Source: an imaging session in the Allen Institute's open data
# While a grating stands still, inhibition in visual cortex changes hands

A striped pattern that stays motionless on a screen might be expected to leave visual cortex gradually quieter. The inhibitory neurons of this mouse did something else. About one in eight answered each new grating and then faded over ten seconds. A group three times as large dipped, waited, and then climbed for many seconds. The next grating reset both. Unless the mouse grew restless, the two trends roughly cancelled, so that activity passed between cells with little change in the average.

Through this exchange the cells kept a precise description of the screen. More than half distinguished two gratings of the same orientation for as long as the gratings stayed, although they barely separated a second such pair. All of this happened in an animal that had not yet learned its task.

## The circuit and the experiment

Inhibitory neurons in primary visual cortex fall into a few families, known from other work. Parvalbumin (PV) cells inhibit the cell bodies of excitatory neurons, and somatostatin (SST) cells inhibit their dendrites. Vasoactive intestinal peptide (VIP) cells and SST cells inhibit each other. Layer 1, just beneath the surface, has its own interneurons, which act on the tips of dendrites.

Here all these families could carry the calcium indicator jGCaMP8s, with no marker to tell them apart. Eight planes, each 400 µm wide and between 36 and 300 µm deep, were imaged about eleven times a second for an hour in one four-month-old female. They held 460 neurons, after removal of 66 likely second images of cells in other planes. Activity is given as ΔF/F, the percentage by which fluorescence exceeds a cell's baseline. Differences in it are given in percentage points.

The mouse was head-fixed on a running disc, in the first stage of change-detection training. At this stage a static, full-screen grating stays on view and occasionally turns by a right angle, and a prompt lick earns water (Garrett et al., 2020, eLife). Water also comes free with the first few changes and after runs of misses. There were 329 changes among four gratings, labelled 0°, 90°, 180° and 270°. A grating lasted 7 to 45 s, typically 9 s, and premature licks prolonged it. In 45 sham trials a change fell due but the screen stayed the same. No pupil or eye measurements were available.

## Early cells give way to late cells

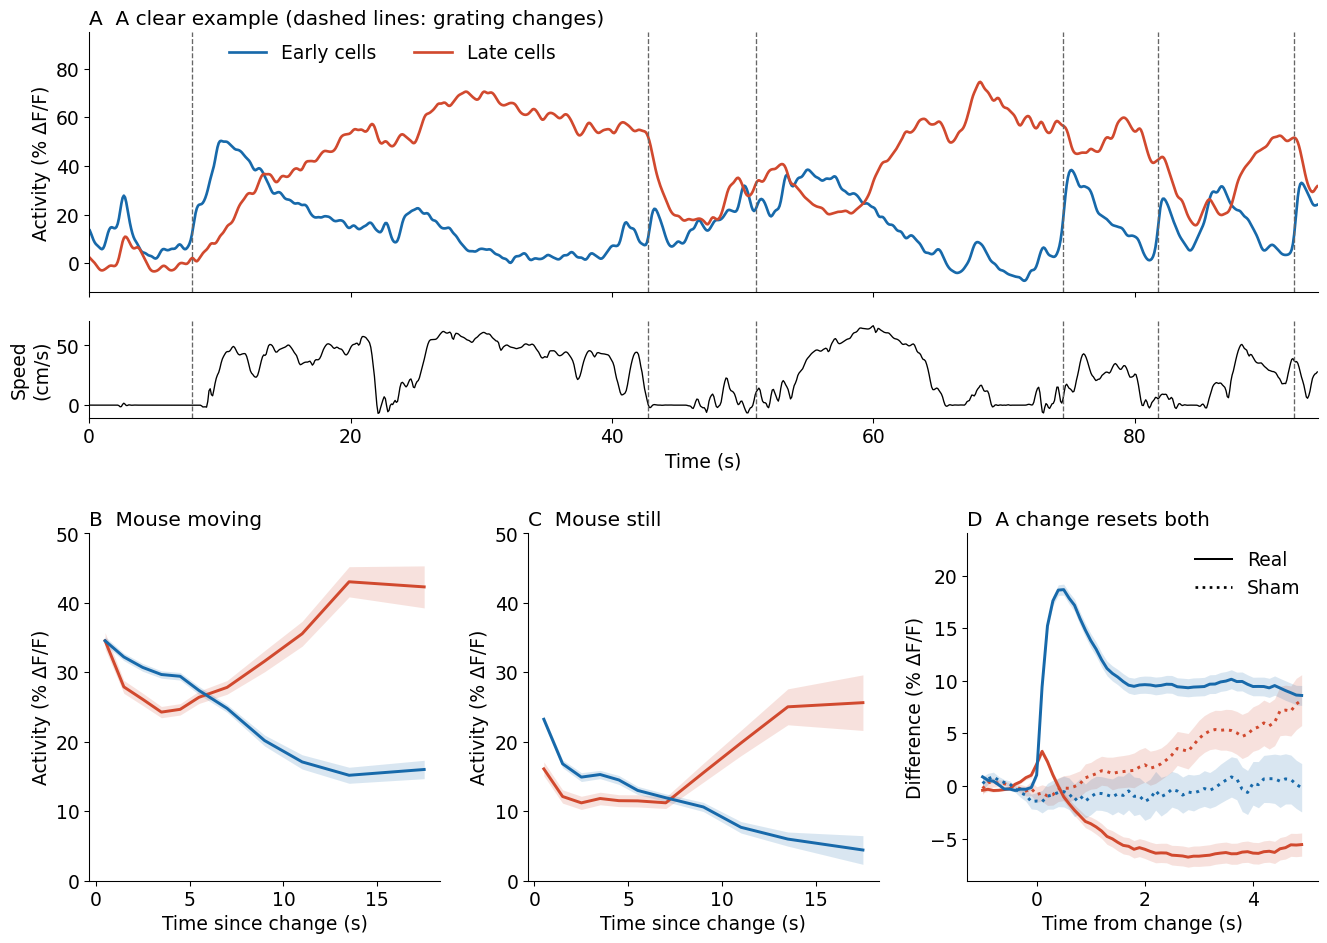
Two sets of cells depended in opposite ways on the age of the grating. Call a grating fresh 2–7 s after it appears, and old after 10 s. After allowing for running, licking and slow drift, 56 "early" cells (12%) were substantially less active for old gratings, and 161 "late" cells (35%) were substantially more active. The two sets are the ends of a continuum, but a cell kept its place on it: the age effects in the two half-hours correlated at 0.90.

In stretches of the session not used to choose them, early cells fell from 22% to 12% ΔF/F as the grating aged, while late cells rose from 19% to 35%. Their curves crossed at about 6–7 s.

Running lifted both groups but was not needed for the exchange (panels B and C; shading shows standard errors). Late cells went from about 27% to 43% when the mouse was moving, and from 10% to 22% when it was still. Early cells roughly halved in both states. Glow from the surrounding mesh of axons and dendrites does not explain the effect, which was typically three to four times larger in the cell bodies.

A new grating reversed the exchange (panel D). Two to four seconds after a real, unrewarded change, early cells were up by 10 points and late cells down by 6. After a sham change, early cells stayed low and late cells climbed a further 4 points. The reset occurred in 54 changes through which the mouse kept running, and in 42 through which it stayed still. Something about the new image therefore turns late cells down.

The exchange was not a pure clock. Long gratings mostly arose because the mouse touched the spout, so they favour restless moments. In the 33 gratings that lasted over 11 s without a lick, early cells fell as usual, from 23% to 12%. Late cells still rose, but by 7 points, against 20 in long gratings with licks (9 against 14 after allowing for movement). The mean of all cells rose from 18% to 26% in gratings with licks and stayed at 18% in those without. The early cells' decline looks like sensory adaptation. The late cells' rise also follows the ageing image, and arousal probably amplifies it.

Mutual inhibition is a plausible mechanism. In other work, SST cells prefer high contrast, whereas VIP cells prefer low contrast and are suppressed by strong gratings (Millman et al., 2020, eLife). During ten seconds of a drifting grating, most SST cells weaken while VIP and PV cells strengthen (Heintz et al., 2022, Nature Communications). A fresh grating could thus drive SST cells, which hold other interneurons down until the drive adapts.

Consistent with this, the 29 early cells below 200 µm seemed to need a pattern on the screen. They averaged 26% for fresh gratings, but only 3% and −2% in the 20 s before and after the task, when the screen was presumably blank. Late cells were not silenced in these periods. Still, calling the deep early cells SST and the late cells VIP or PV is a guess. If it is right, an unchanging scene gradually relieves excitatory dendrites of SST inhibition, which could ready them for the next event.

## Half the cells distinguish gratings of the same orientation

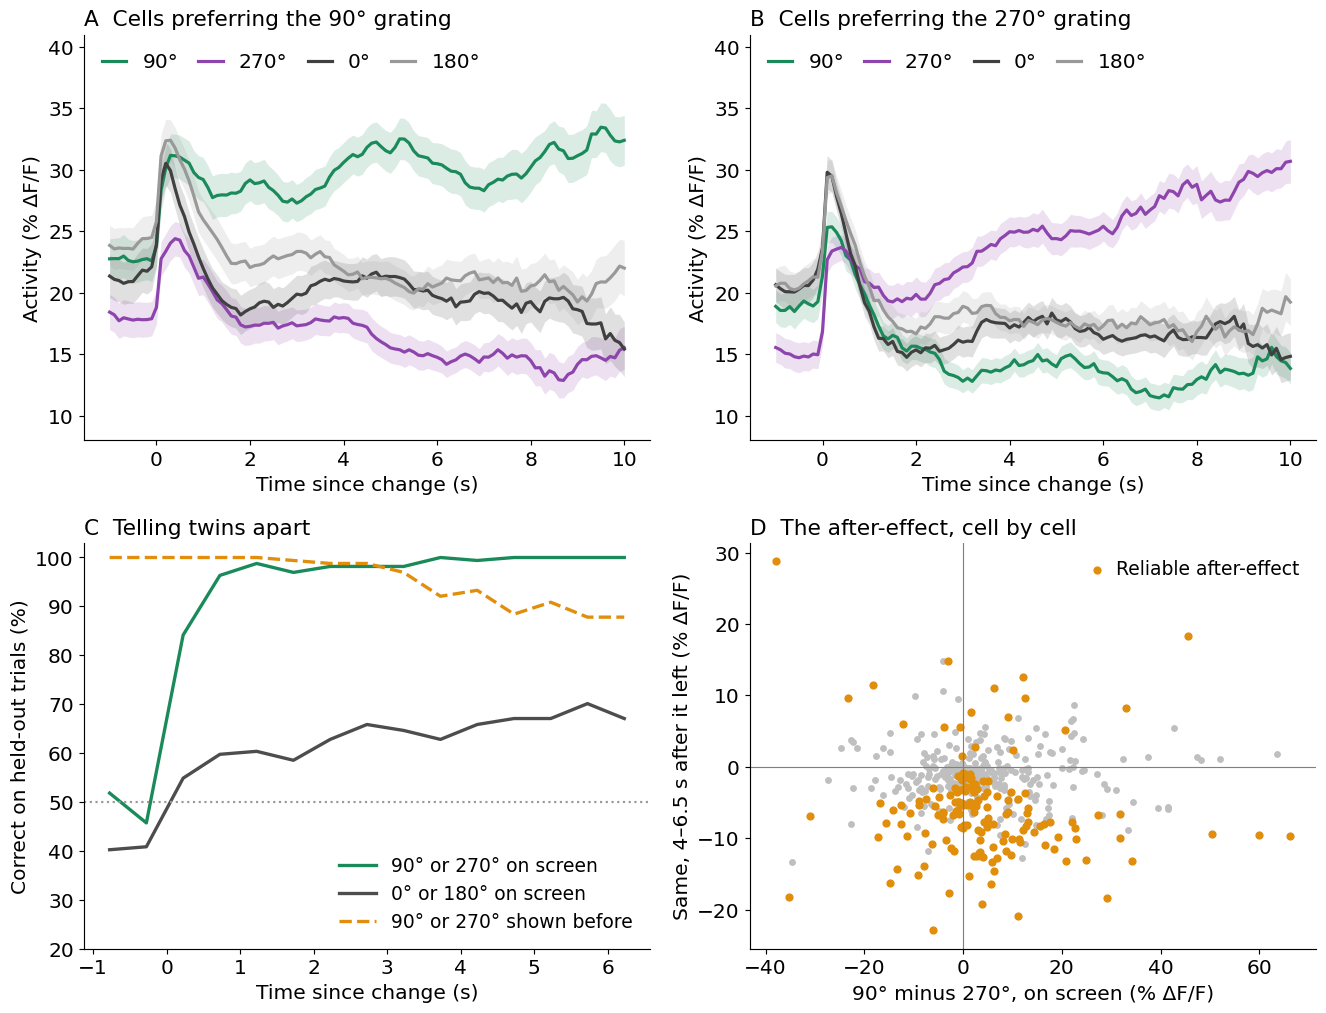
The four gratings form two pairs of twins. A static grating turned by 180° keeps its orientation, and at most its light and dark bars change places. Cells that cared only about orientation would treat twins alike.

With twins averaged, 60% of cells favoured one orientation 4–6.5 s after a change, split about evenly between the two. Only half as many, however, showed that preference reliably for both the 90° and the 270° grating. Indeed 268 cells, or 58%, distinguished 90° from its twin at 270°. Of these, 175 preferred 90° and 93 preferred 270°, with a median difference of 11 points. For both sets, the average response to the perpendicular gratings lay between the responses to the two twins (panels A and B). The same orientation could be their best stimulus or their worst.

The population identified which twin was on the screen in all 164 held-out presentations. Running and licking identified it in only 55%, close to chance. Among selective cells, 99% had the same preference in both half-hours, and the difference was six times larger in cell bodies than in the surrounding tissue. It was present when the mouse was still, and nearly doubled when it moved.

This signal did not adapt away. It reached half its final size in about 2 s and levelled off near 8 s, though slow calcium accumulation probably accounts for part of that rise. The twins remained perfectly distinguishable in the 13 presentations that lasted beyond 20 s, and at the moments when late cells dominated most. Whatever the handover does, it does not erase the image from this circuit.

The likely source is sensitivity to where light and dark bars fall. The standard grating repeats every 25° of visual angle, so a small patch of cortex may look mostly at one broad bar or edge. Interneurons that pool nearby excitatory cells would inherit that local bias. Neighbours shared preferences only modestly, however: 64% of selective pairs within 50 µm agreed, against 55% of pairs over 200 µm apart.

The surprise is that the other twins behaved quite differently. Only 10 cells distinguished 0° from 180°, and the whole population managed 77% correct over the same 4–6.5 s window. Eye movements could explain this, since head-fixed mice make saccades almost entirely in the horizontal direction (Zahler et al., 2021, eLife). If 90° and 270° are horizontal stripes, such movements would leave their retinal image intact while scrambling that of vertical stripes.

That account predicts more variable responses to 0° and 180°, and they were not more variable. Alternatively, this patch of cortex may have viewed a spot where those two gratings looked alike. Without the screen images or eye positions, the cause stays open.

## The previous grating leaves a trace for about ten seconds

The cells also carried the recent past. Between 4 and 6.5 s after a 90° or 270° grating had been replaced, the population still revealed which one it had been on 96% of held-out trials. Briefer samples gave about 90% (panel C above). When the new grating stayed long enough, accuracy was still 78% at 10 s, and no longer reliably above chance at 12 s. The 0° and 180° twins left no such trace, at 49%.

The trace was more than a fading copy of the old response. The original difference halved within about a second of the change. By 4–6.5 s, a cell's after-effect was unrelated to the preference it had shown while the grating was visible (correlation −0.04; panel D). Some cells kept their preference, some reversed it, and others acquired one. About a third of all cells showed a reliable after-effect, and 89% of those were less active after 90° than after 270°.

A plausible cause is local adaptation, in the retina or later, like that behind an afterimage. Seconds of exposure to fixed bars would leave some inputs tired and others rested, so the same new grating would arrive through a differently weighted set of inputs. Nothing here suggests that the mouse used this trace as a memory.

## Deep cells mark a change briefly, and layer 1 cells linger if the mouse is moving

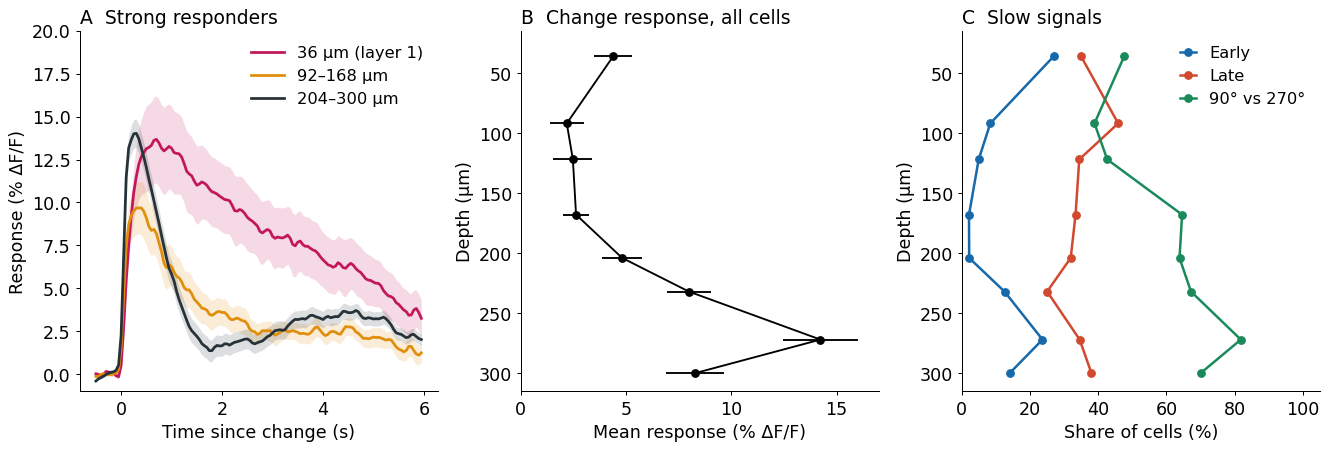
The change itself excited 310 cells (67%) in the first half second and lowered activity in 59 (13%). No cell responded to sham changes. Activity began to rise within about a tenth of a second in every plane, and the burst was also clear when the mouse stayed still.

Its size depended on depth. The average cell gained 2 points at 92–122 µm and 9 points at 204–300 µm, with a maximum of 14 at 272 µm. Selectivity between the 90° and 270° twins also grew with depth, from 43% of cells in the top three planes to 71% in the bottom four. Both gradients would fit stronger visual drive near layer 4, or a larger share of PV and SST cells there.

Layer 1 had its own timing. Among strong responders, whose average response peaked above 5 points, the typical deep cell peaked at 0.3 s and had fallen to half by 0.75 s. The typical cell at 36 µm peaked at 0.65 s and did not fall to half until about 3.5 s. Averaged over all changes, responses stayed above half their peak beyond 2 s in 17 of 24 layer 1 cells, but in only 21 of 196 cells below them.

This lingering depended on behaviour. When the mouse stayed still, the layer 1 responders gained 9 points and fell to half by about 1 s, and none lasted beyond 2 s. When it kept moving, they gained 20 points and took about 3 s. The deep responders gained 14–15 points and halved within about a second in both states.

Layer 1 interneurons are known to produce prolonged inhibition of distal dendrites (Abs et al., 2018, Neuron). The slow cells here could extend that inhibition for seconds after a change, perhaps when an arousal input coincides with the visual one. Slow clearance of calcium is an unlikely explanation, since the same cells were quick at rest and faded as fast as deep cells when a run ended.

Early cells formed two bands. They made up 27% of the layer 1 plane and 24% of the plane at 272 µm, but only 2% at 168–204 µm. Late cells made up 25–46% at every depth, which suggests that they include more than the mainly superficial VIP family.

The burst hardly habituated. Among excited cells it averaged 10, 8, 10 and 9 points in successive quarters of the hour, with no reliable trend. It depended only weakly on how long the preceding grating had stayed, and not detectably on whether the previous change had been rewarded. Adaptation in this circuit was strong over seconds and largely undone by each new grating.

## Movement lifts nearly every cell

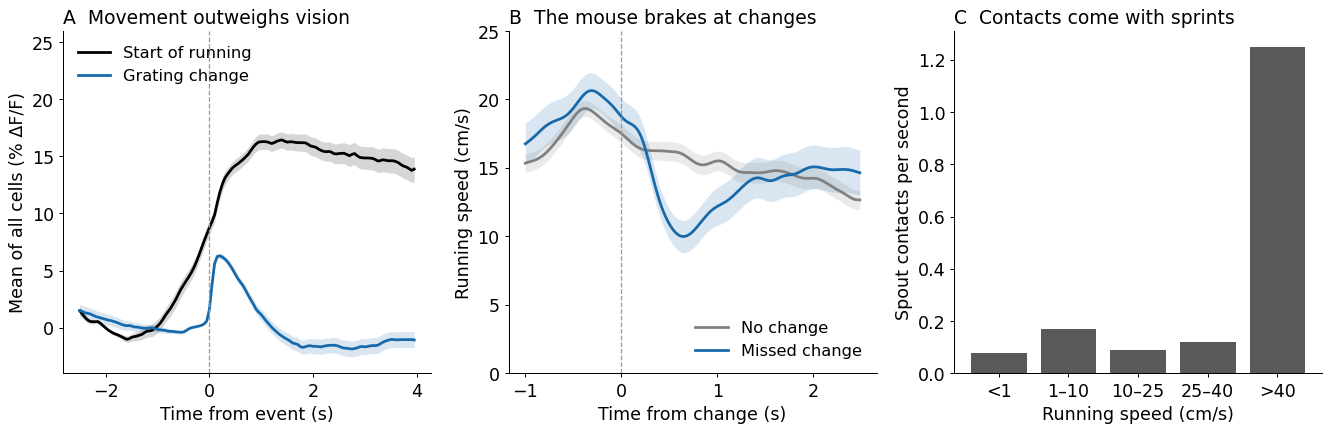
The visual signals rode on a larger signal of behavioural state. The mouse moved for 56% of the task, and 435 cells (95%) were more active when it did. Only six were less active, mostly deeper than 200 µm. Mean activity was 11% at rest and 27% during movement. For the median cell, running predicted 20% of the variation in held-out activity, whereas the identity and age of the grating predicted 5%.

Across 127 starts from rest, the population rose by 16 points, compared with 6 for a grating change (panel A). About a third of that rise was complete 0.3 s before the disc began to turn. This lead suggests a central arousal or motor signal, although small postural movements could also precede a run. Shifts of the brain under the microscope are an unlikely main cause, since they should brighten some cells and dim others.

More than 90% of both early and late cells joined in. This agrees with reports that locomotion excites VIP, SST and PV cells alike when a visual stimulus is present (Pakan et al., 2016, eLife). Here movement set the overall level of inhibitory activity, and the age of the image shifted which cells supplied it.

## The mouse reacted to changes that it did not report

By the task's measure the mouse detected nothing. It licked in time on 11 of 298 scored changes (4%) and on 4 of 45 sham changes (9%). It left 15 of its 31 free rewards untouched for at least 9 s.

Its legs showed otherwise (panel B). On 98 unrewarded, lick-free changes that found it running, it began to brake after about 0.2 s and slowed from 20 to 11 cm/s. At comparable moments without a change, speed slipped only from 19 to 16 cm/s. Braking was equally strong in both half-hours. It resembles an orienting pause, and its size was unrelated to the size of the inhibitory burst on the same trial.

Even the recorded licks may overstate its effort. Away from rewards, spout contacts came at 1.2 per second during sprints above 40 cm/s and 0.1 per second otherwise (panel C). Some may have been accidental.

Water registered in these cells only when the mouse took it. After 26 of the 42 rewards it did not lick for at least 3 s, and no cell distinguished those changes from unrewarded ones. On the 12 occasions when it licked within 2 s, 93 cells (20%) responded differently 1–3 s after the change, after allowing for running, and 68 of them were less active. This could reflect the act of licking as much as the reward.

In this one session, then, the inhibitory circuit already signalled that the scene had changed, what it now was, roughly how long it had stayed and, for one pair of gratings, what it had been. The animal reacted to the changes too. What it apparently had yet to learn was that they were worth a lick.

